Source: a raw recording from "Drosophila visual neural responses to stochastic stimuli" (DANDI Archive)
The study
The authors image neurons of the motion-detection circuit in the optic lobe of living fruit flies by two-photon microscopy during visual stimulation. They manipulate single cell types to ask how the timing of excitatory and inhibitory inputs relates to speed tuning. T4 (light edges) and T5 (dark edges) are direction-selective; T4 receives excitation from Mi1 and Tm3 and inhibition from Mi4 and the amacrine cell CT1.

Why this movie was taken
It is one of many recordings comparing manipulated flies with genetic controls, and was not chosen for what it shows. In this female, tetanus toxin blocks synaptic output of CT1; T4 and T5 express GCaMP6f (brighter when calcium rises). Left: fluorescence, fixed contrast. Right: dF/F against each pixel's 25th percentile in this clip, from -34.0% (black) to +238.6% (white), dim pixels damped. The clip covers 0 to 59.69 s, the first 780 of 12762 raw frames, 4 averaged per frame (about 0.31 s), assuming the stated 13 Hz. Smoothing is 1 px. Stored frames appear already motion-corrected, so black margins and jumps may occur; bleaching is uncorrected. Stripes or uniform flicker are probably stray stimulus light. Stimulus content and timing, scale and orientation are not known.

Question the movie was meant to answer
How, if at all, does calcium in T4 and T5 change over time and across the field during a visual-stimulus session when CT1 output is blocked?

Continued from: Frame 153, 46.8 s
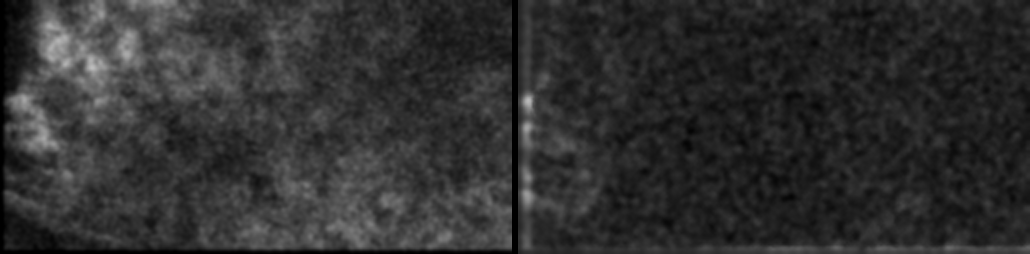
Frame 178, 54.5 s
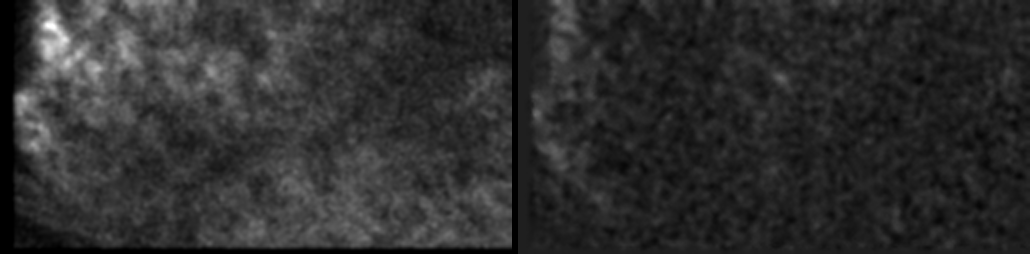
T4/T5 calcium rises twice in this interval, first midway across the tissue and then in the terminal-rich patch. At 48.0 s a diffuse mid-tissue column lifts, and at 48.3 s a small spot stands out in it. By 48.6 s it carries one sharp bright spot and a short curved process, clear in both raw GCaMP6f fluorescence and dF/F; at 48.9 s it is fading as a weaker group farther from the patch brightens. Nothing distinct remains by 49.5 s. An elongated column followed by its neighbour would fit a moving edge exciting adjacent retinotopic positions, but two groups make this tentative.

After a quiet spell, the terminal-rich patch and its neighbouring cluster rise together at 53.2 s, much as they did at 8.3 s. They go from near zero to about 45% dF/F within one 0.3 s step, stay high through 54.2 s and fall to a residue at 54.5 s, so the response lasts about 1.2 s. Brief depolarisation of a few densely packed neurites, followed by calcium clearance, would fit. The margin lies in nearly the same place at 53.2 and 54.5 s, so sideways movement does not explain the fall, though a change in depth still could. The quiet stretches again show that blocking CT1 release does not by itself keep these neurites active.

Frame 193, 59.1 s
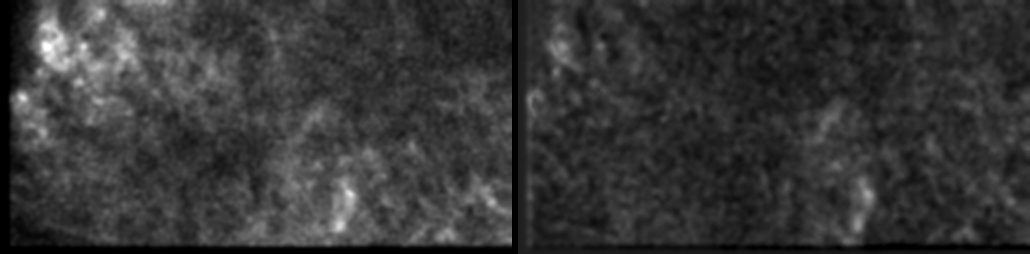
T4/T5 neurites become active in an ordered series, each group farther from the terminal-rich patch. After the patch's response at 53.2 to 54.2 s, a compact spot with a diffuse halo brightens mid-tissue at 55.4 s for about one sample. An elongated band of branched neurites beyond it follows, peaking at 56.6 s, then a weaker strand in the distant neuropil at 57.5 s. Beside that strand an angular process at the tissue border also appears at 57.5 s, is by far the brightest structure at 57.8 s and dims through 58.5 s. Part of it may be border tissue entering the frame, because the margin moves just then.

A moving edge exciting neighbouring columns in turn would explain the order. However, four other flies, two of them controls, are almost silent between 53 and 57 s, when background calcium is also low in all of them. The shared stimulus therefore may not have been crossing the field, and separate local inputs, this fly's own movement or chance are real alternatives.

At 58.2 s several swellings in the patch brighten, and by 59.1 s a stout process with a fainter strand beside it lights up mid-tissue, as average dF/F begins to climb. Local, brief responses evidently survive without CT1 release.

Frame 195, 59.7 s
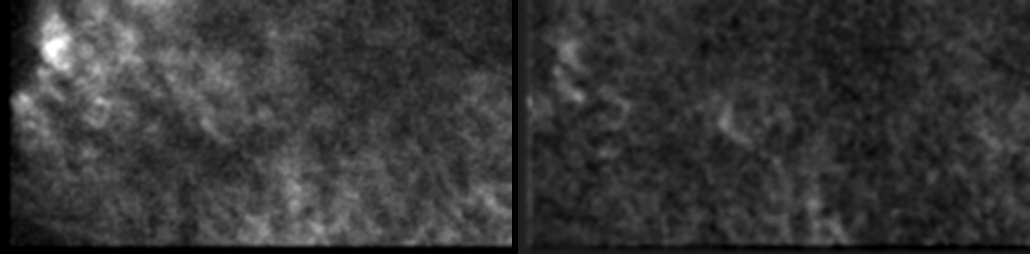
The clip ends with T4/T5 calcium rising gently across the field, while the sharpest local signal disappears. The stout process is largely lost within one 0.3 s step, and the strand beside it vanishes too; a fall that abrupt is more likely focus than clearance. Meanwhile the terminal-rich patch changes from separate puncta to a smoother, brighter mass, holding about 30 to 35% dF/F, although the tissue margins barely move, which also suggests a small depth change. Weak vertical strands next to the lost process, and a small angled neurite nearer the patch at 59.7 s, may be newly focused or mildly active. Average dF/F has climbed to about 15%, and the other flies, controls included, become more active in these last seconds, so another stimulus has probably begun.

Over the minute, T4/T5 activity without CT1 release stayed local and mostly brief, with a few responses lasting two seconds or more and repeated returns to rest. Excitation and some means of ending it evidently remain, perhaps including Mi4 and C3 inhibition for T4. The control flies show the same local, brief and partly travelling responses, so these features do not reveal the loss of CT1. Selectivity and speed tuning cannot be judged without knowing the stimulus.

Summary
T4 and T5 cells compute local motion direction from excitatory and inhibitory inputs with different timing. When an input depolarises them, calcium enters through voltage-gated channels and GCaMP6f brightens. Tetanus toxin should silence CT1 release here, leaving Mi1, Tm3, Mi4 and C3 input to T4; T5 loses its only inhibitory columnar input (PMC6338461).

Calcium changed on two scales. Average dF/F across the field jumped to about 31% at 0.3 s, rose slowly to about 29% near 13 s, jumped again to about 29% near 34 s, and was near zero around 3 to 8, 30 to 32 and 47 s. On top of this came local events. Activity moved outward from the terminal-rich patch at 11.7 to 15.1 s and again at 25.2 to 27 s, the distant cluster then lingering to about 29 s. The strongest event, at 32.9 to 35.7 s, ran the other way: from the far end, through a compact group peaking at 34.2 s, to a neighbour nearer the patch peaking at 34.8 s. Smaller events included the patch at 5.8, 8.6 and 53.2 s, two groups at 19.7 and 20.9 s, a chain near 44 s and a mid-tissue column at 48.6 s.

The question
Partly answered. T4/T5 calcium rose in small groups at different places and times, typically above half peak for about 0.9 s, a few for 2 s or more, over a slower field-wide rise and fall. CT1 release is therefore not needed here for local excitation, travelling activity or recovery. Comparison with two other CT1-blocked flies and two genetic controls (Mi1 and Mi4 driver lines, so not exactly matched) shows the same slow field-wide time course and, in both controls, travelling activity in the same periods. Typical half-peak durations there were 0.6 to 0.9 s, and this fly's local peaks were smaller than theirs. One control also had a local response lasting about 3 s. So nothing here shows enlarged or prolonged responses after CT1 block, but expression level, imaged region and small numbers prevent a firm conclusion. Movement still confounds some details, notably at 32.9 and 59.4 s. Without the stimulus, selectivity and speed tuning cannot be judged.

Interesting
Activity travelled away from the patch at about 12 to 15 and 25 to 27 s and toward it at 33 to 35.5 s. Two other flies, one a control, have bands crossing their fields in one direction at about 12 and 25 s and in the opposite one at about 34 and 47 s. This fits an edge sweeping the retinotopic map one way, then back. Confidence is high for the 33 s sweep and moderate for the weaker ones. Aligning to the stimulus would test it directly.

Another ordered series, at 53.2, 55.4, 56.6 and 57.5 s, came when the other flies were almost silent. It could be spontaneous, driven by this fly's own movement, or chance. Confidence in a stimulus sweep is low. Recording behaviour and repeating the same stimulus would separate these.

The field-wide rise could be weak activity of many cells, out-of-focus fluorescence from active ones, or partly stray stimulus light. The area outside the tissue brightens less than the tissue, so light alone is unlikely. Confidence is moderate that it follows the stimulus, low on its source. A calcium-independent red marker and trials with the display on but the laser off would test it.

